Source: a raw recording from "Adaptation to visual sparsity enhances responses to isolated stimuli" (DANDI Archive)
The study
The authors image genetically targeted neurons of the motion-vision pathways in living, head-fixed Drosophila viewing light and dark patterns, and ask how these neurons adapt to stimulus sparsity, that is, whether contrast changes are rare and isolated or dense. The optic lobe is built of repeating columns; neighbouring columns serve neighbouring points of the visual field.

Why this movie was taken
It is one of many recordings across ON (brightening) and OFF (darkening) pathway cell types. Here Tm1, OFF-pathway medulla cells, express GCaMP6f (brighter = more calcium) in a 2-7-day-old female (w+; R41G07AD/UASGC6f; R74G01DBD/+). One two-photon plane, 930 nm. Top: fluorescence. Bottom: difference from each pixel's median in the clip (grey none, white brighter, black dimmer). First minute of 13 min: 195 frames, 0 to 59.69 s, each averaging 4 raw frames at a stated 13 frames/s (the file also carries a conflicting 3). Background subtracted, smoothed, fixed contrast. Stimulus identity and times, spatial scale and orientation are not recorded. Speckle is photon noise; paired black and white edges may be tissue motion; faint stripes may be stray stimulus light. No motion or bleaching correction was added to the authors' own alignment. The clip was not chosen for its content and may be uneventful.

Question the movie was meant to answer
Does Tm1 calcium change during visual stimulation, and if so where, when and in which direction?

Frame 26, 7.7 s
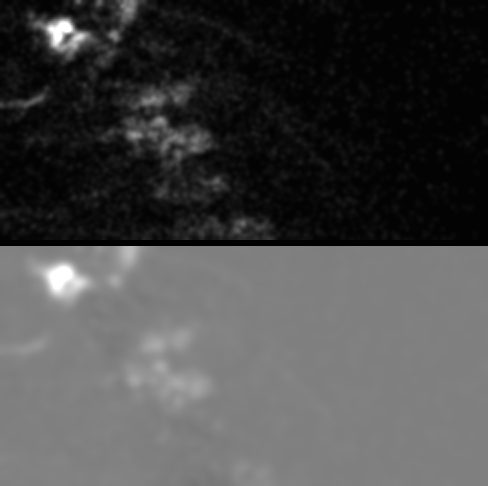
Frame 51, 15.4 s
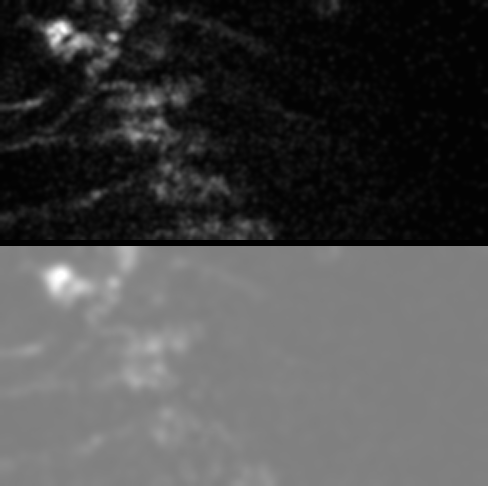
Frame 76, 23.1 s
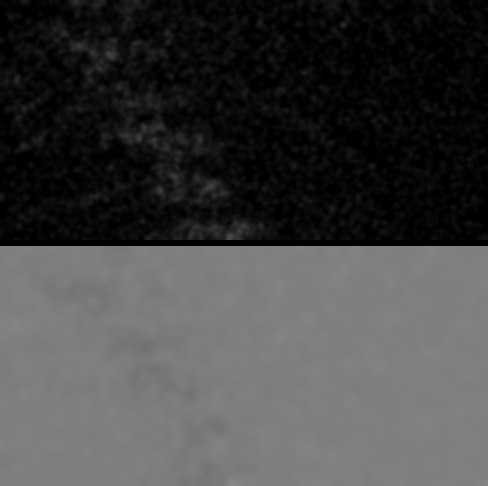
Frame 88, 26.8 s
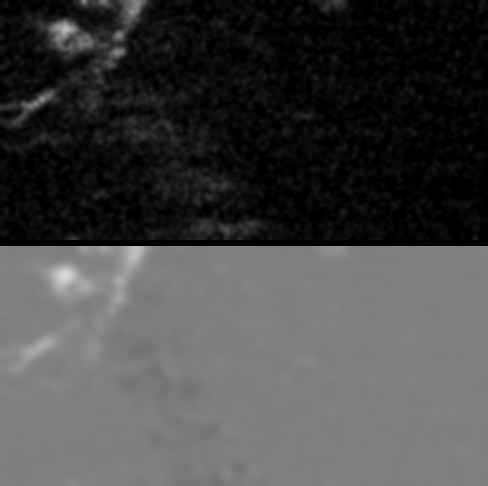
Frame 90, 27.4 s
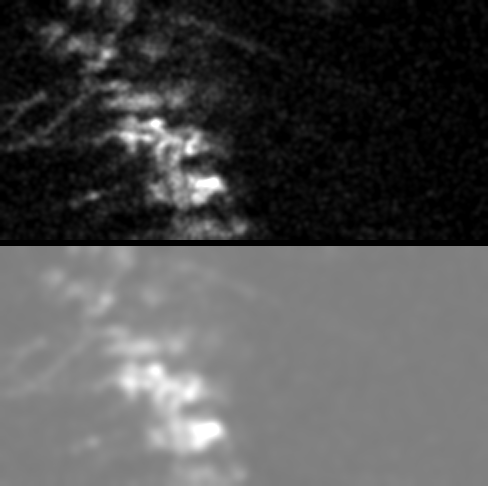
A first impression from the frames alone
Inner and outer halves of the same clump behave as separate calcium units, and the inner half goes with the neurite. Seen: in the neighbour clump, the inner part brightens with its beaded neurite at 4.9, 15.1 and 45.8 s. The outer part dominates with little or no neurite signal at 16.9 s, and with only a short neurite bead at 27.4-27.7 s. In the middle clump the inner half lights with a straight neurite at 42.5 s, while the outer half flares nearly alone at 11.7 s and again in the same place at 49.2 s. The notes called partial activity weak evidence at 46.2 s, because both parts filled together then, but the same split recurs in two clumps across rhythm, waves and local transients. Inference: neighbouring cells cut obliquely would be the simple explanation. If both halves belong to one Tm1 cell, whose arbors occupy several medulla layers, its compartments would carry different calcium signals.

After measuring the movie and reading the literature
Two clump halves are probably two neighbouring cells
In the two clumps measured, the inner and outer halves really do light up partly independently, but each outer half has a faint process of its own and in one clump the firing order reverses between waves, so they are probably neighbouring cells and not compartments of one cell.

What is missing comes first: no single-cell label, z-stack, stimulus record or raw 13-minute trace was available, so whether two regions are two cells is inferred.

What is seen is solid. In 2 of 2 clumps the inner and outer parts carry different signals. In the lower clump the inner part follows its neurite at r=0.97 and the outer at 0.73; given the inner part, the outer has no positive relation to that neurite (-0.55). The middle clump's outer part flares alone at 11.7 s (dF/F 3.56 against 0.23) and 49.2 s. Its inner-neurite pairing is weaker, falling to 0.56 outside waves. Pixels within one part agree at 0.96-0.99, and the split remains in nearly still frames.

Neighbouring cells explain this best. Both outer halves have a faint process of their own, 1.6 to 2.7 times dimmer than the obvious neurites, stronger than any of 179 time-shifted controls, though the lines were chosen from the same maps. In the middle clump the inner part leads by almost one frame (about 0.3 s) near 27 s and the outer leads by the same near 39 s; there is no lag near 46 s and a smaller outer lead near 55 s. Comparing halves of a single ROI gives a lag over half a frame in only 2 of 81 events. Fronts also cross at different angles in different waves. A fixed spread from neurite to tip would not reverse.

Some results do not help. The lower clump shows no resolved lag in any of four waves. Among touching units in 3 Tm1 movies, 30 of 35 pairs reverse order but 5 do not, mostly on two or three events. An automatic search found a leading process for 19 of 43 units and made visible errors. One outer process is weak before the waves.

Processing matters as follows. The movie averages four raw frames (0.31 s), so lags under about half a frame cannot be read. Smoothing and a single-plane projection can merge neighbours into an apparent clump, which is the proposed explanation; they would not create two time courses. Unregistered data give the same lags. The one-minute excerpt limits this to four waves.

The nearest opened work, PMC6338461, shows Tm1 terminals are compact and columnar; PMC8371135 shows that they respond locally. Nothing of substance is left as new. The source's full text was not available. I put neighbouring cells at about 88% and compartments of one cell at about 8%.

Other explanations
TWO COMPARTMENTS OF ONE Tm1 CELL, about 8%. For: parts touch, co-activate in waves, and in the lower clump show no resolved lag. Against: apparently separate processes (2 of 2 halves) and reversal of lag in the middle clump, unlike a fixed inner-to-outer spread. Local inputs to two compartments could in principle also reverse order. The several-layers premise is doubtful for this plane: in the lobula Tm1 terminals lie wholly in Lo1 (PMC6338461); in the proximal medulla one arbor layer is expected (established anatomy). The plane is not recorded.

OFF-TARGET OR OUT-OF-PLANE CELL forming one half, about 3%. Still two cells; not distinguishable here.

MOTION, FOCUS OR NOISE as the whole account, about 1%. Against: persists in still frames and within-ROI halves agree at 0.96-0.99; same-ROI lag null nearly empty.

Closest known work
PMC6338461 (passages opened), the nearest: EM of the lobula; Tm1, Tm2 and Tm9 have small columnar terminals, Tm1's wholly in Lo1, in repeated columnar units. Same: one compact terminal per column predicts separately active neighbours. Differs: anatomy, no calcium.

PMC8371135 (passages opened): GCaMP6f in axon terminals of Tm1, Tm2, Tm4 and Tm9, ROIs drawn by hand on stereotyped cell shapes; all four respond to OFF bars in a constrained region of the screen. Same: local receptive fields, so adjacent terminals can differ in time. Differs: no inner/outer comparison in the passages read.

Left as new: nothing of substance; only this example, in two clumps of one fly, of neighbouring units that look like one clump. CT1 compartmentalisation is a lead from memory only (not returned by). No report of compartments within one Tm1 arbor was found.

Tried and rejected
First NMF call failed on a version argument, rerun as a check. Correlation against distance along depth and along the band was not decisive; several of its automatic seeds fell on background. The upper-left neurite as feeder of mid_out (r 0.70) was set aside, not excluded, because a closer streak gives the higher partial correlation, 0.47 against 0.38. Whole-recording lag is zero at 0.31 s sampling, so lags were taken event by event; two late events (57-58 s) gave undefined or implausible lags over 2 frames, where separate events merge, and are not used. A process census was too unreliable to use. A first fixed box below the beaded neurite did not favour nb_out (0.15 against 0.21 for nb_in); the later line fits the streak better but was placed after looking. Segmentation thresholds are arbitrary and unit counts approximate.

